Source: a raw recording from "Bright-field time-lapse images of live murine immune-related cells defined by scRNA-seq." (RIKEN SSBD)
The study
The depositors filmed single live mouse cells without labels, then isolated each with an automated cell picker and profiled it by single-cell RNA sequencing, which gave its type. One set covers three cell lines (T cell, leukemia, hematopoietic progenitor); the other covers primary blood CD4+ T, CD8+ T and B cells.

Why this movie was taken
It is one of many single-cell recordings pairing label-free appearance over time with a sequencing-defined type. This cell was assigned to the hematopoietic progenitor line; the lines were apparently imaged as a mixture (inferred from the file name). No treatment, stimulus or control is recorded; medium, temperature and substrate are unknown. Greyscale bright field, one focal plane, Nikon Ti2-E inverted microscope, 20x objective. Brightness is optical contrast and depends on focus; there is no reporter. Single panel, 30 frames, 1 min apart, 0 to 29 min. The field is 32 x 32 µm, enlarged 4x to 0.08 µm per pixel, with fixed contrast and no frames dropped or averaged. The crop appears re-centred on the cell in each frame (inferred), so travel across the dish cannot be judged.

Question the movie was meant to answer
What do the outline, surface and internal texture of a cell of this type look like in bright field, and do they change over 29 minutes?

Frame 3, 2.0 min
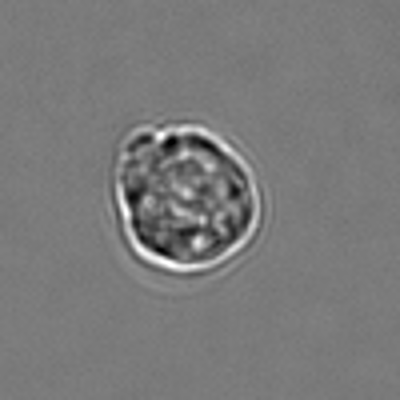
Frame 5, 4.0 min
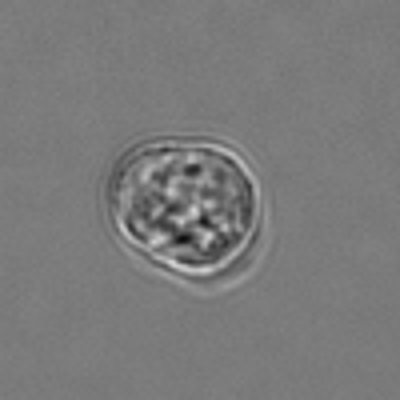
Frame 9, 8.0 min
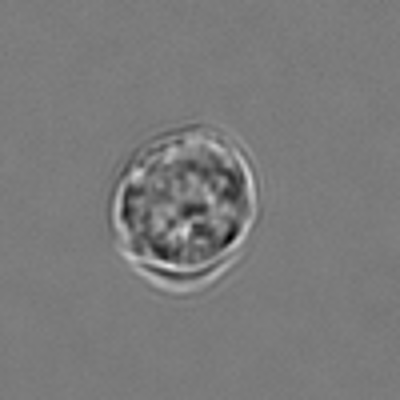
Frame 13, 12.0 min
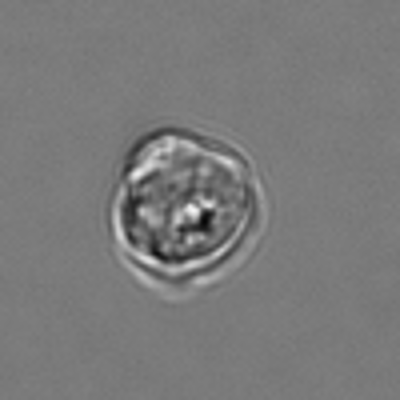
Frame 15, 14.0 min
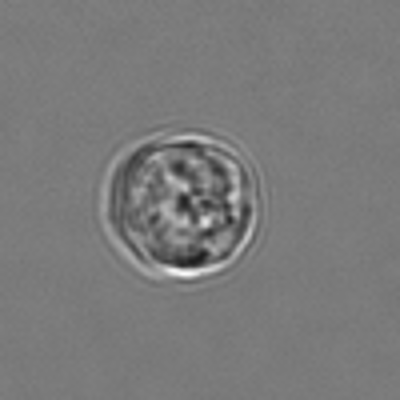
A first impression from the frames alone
The moving caps may be the edge of one persistent second lobe, or of a second cell, seen at another height. At 23 min two nearly complete outlines cross, each about 11 µm across, with their centres about 4 µm apart. Weaker paired arcs occur earlier. At 5 min a crescent lies outside one side while a dark arc runs inside the opposite side of the body. At 6 min the granular body is separated from the outline opposite a faint rim, and paired inner and outer arcs return at 20 to 22 min. A separate bleb explains an outer crescent, but it does not readily explain a matching arc inside the far side. One tilted, two-lobed body whose lobes slide or tilt past each other could produce caps, opposed protrusions and apparent rounding (lobes aligned along the viewing axis) without repeated blebbing. A stacked cell doublet would look similar and would matter here, because the picked sample would then be a mixed transcriptome. This is inference: several cap frames show no clear matching arc, and the single outline at 25 min requires near-perfect alignment.

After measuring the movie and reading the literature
Crossing outlines are probably one lobed cell
A blood-progenitor cell that in one of 30 frames shows two nearly complete crossing outlines is more likely one cell with smooth bulges around a single grainy core than two stacked cells, though label-free images in one plane cannot prove it.

First, what could not be tested. There is no focal stack, dye, wide field or RNA count, so neither the bleb identity of the lobes nor the cause is established, and the main texture evidence rests on one frame of one cell.

The first reader asked whether faint crescents beside this progenitor cell are one lasting second lobe, or a second cell at another height. The striking frame is real: in 1 of 30 frames, at 23 min, two nearly complete outlines about 11 and 10 um across cross, centres about 4 um apart. A matching inner arc stands out in 5 of 23 frames, against about one expected, so pairing is real but not constant; that test sometimes misplaces faint crescents. Joint circles give 10-11 um in six frames, but separate arcs range from 7.2 to 12.7 um. One disc of constant diameter is therefore not shown.

Is it two cells? At 23 min the grain sits in the overlap, and both areas covered by one outline are smooth. Matched patches in single-outline cells were as smooth in 4.0% (lower-right) and 0% (upper-left) of 552 placements; those placements come from only three cells and are not independent. In simulated doublets at the same offset both lobes were this smooth in 0, 2 or 4% of 150, depending on blur. Against my reading, the overlap itself is compatible with a doublet: 6-26% of simulations reach its ratio, and one smooth control cell matches the lower-right lobe in 8-9% of placements. A second argument is height: stacked round cells should differ by 9-10 um and give fringes near 2 um, but all edges show 0.4-0.96 um. This is uncalibrated and fails for flattened cells.

The best reading, inferred, is one cell with one grainy core and broad smooth lobes, followed by a single outline by 26-29 min. The inner arc may be the core margin or the edge of a lobe above or below the body. A short-lived two-lobed shape at 20-24 min remains open, because texture does not separate it from large blebs.

Could the recording produce it? Frames are neither averaged nor dropped, and none are duplicated. But a transparent cell in one plane superimposes edges from different heights, which is how crossing outlines arise; re-centring hides travel and one-minute sampling hides whether a lobe persists between frames.

None of five opened movies repeats the crossing outlines; caps or blebs appear in two of three other progenitor cells. The record has no paper. The nearest known work, PMC3206950, shows large blebs on rounded, weakly attached cells. What is left as new is one unusual view of that kind.

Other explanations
(1) One persistent two-lobed body that tilts or slides (about 17%). For: joint discs of 10-11 um in six frames; 5 of 23 frames with a paired arc against about 1 expected; crescent mostly on the lower side from 2 to 19 min, by eye. Against: 18 of 23 frames without a stand-out partner; separate arc diameters 7.2-12.7 um; single outline in the last 4 min. The texture test does not separate this from large blebs on one core, so for 20-24 min it stays open.
(2) Stacked cell doublet (about 7%). For: each outline is the size of one progenitor; the overlap texture alone is compatible; footprint area cannot exclude an aligned pair. Against: both lobes are too smooth in 96-100% of simulated doublets; two touching 10-11 um spheres offset 4.1 um must differ 9-10 um in height, predicting fringes near 2 um against 0.4-0.96 um seen. That fringe argument has no focus-series calibration and fails if the cells are strongly flattened; the only out-of-focus example (plate16_70 frame 17) may also be motion-blurred.
(3) Optical ring, focus or splicing artefact (about 2%). Against: asymmetric outlines with real-edge fringes, no duplicated frames.

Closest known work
Nearest: PMC3206950 (passages opened): rounded, weakly attached COLO 320DM cells form large cytoplasmic blebs in DIC, extensively after 10 min of fresh serum. Same: large blebs on round, loose cells. Differs: human tumour line, known stimulus, focus on micronuclei, no crossing outlines in the passages read. Left as new here: only the near-equal crossing outlines, in one frame of one mouse progenitor-line cell.
PMC6414319 (passages opened): dissociated single human embryonic stem cells show dynamic, non-apoptotic blebbing in the first hour after plating. Differs: cell type, phase contrast.
PMC6391022 (abstract passage opened): bleb inflation redistributes material at constant cell volume in zebrafish germ cells, in vivo.
PMC4328143 (passages opened): zebrafish embryo progenitors become stable-bleb cells, also in suspension; one polarised bleb.
PMC7817837 (passages opened): cytoplasm flows into expanding blebs. PMC9337749 (opened with a term search, no passages returned).

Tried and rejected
Unconstrained two-circle search: second circles in controls score about as well (median new coverage 0.53-0.69 against 0.57), so it does not discriminate. First script failed. First texture masks included the dark rim and a dark granule (lower-right variance 502); redone in a check. Whole-annulus texture reference was not matched in shape and made lobes look smoother than every reference; replaced by matched patches, where 4% of placements are as smooth as the lower-right lobe. Texture adding in a doublet was not decisive. Footprint area (main median 155 um2, other progenitors 137-230) cannot tell an aligned doublet. Core contour too rough. Crescents in other frames are too narrow for the texture test. Crescent direction was judged by eye.

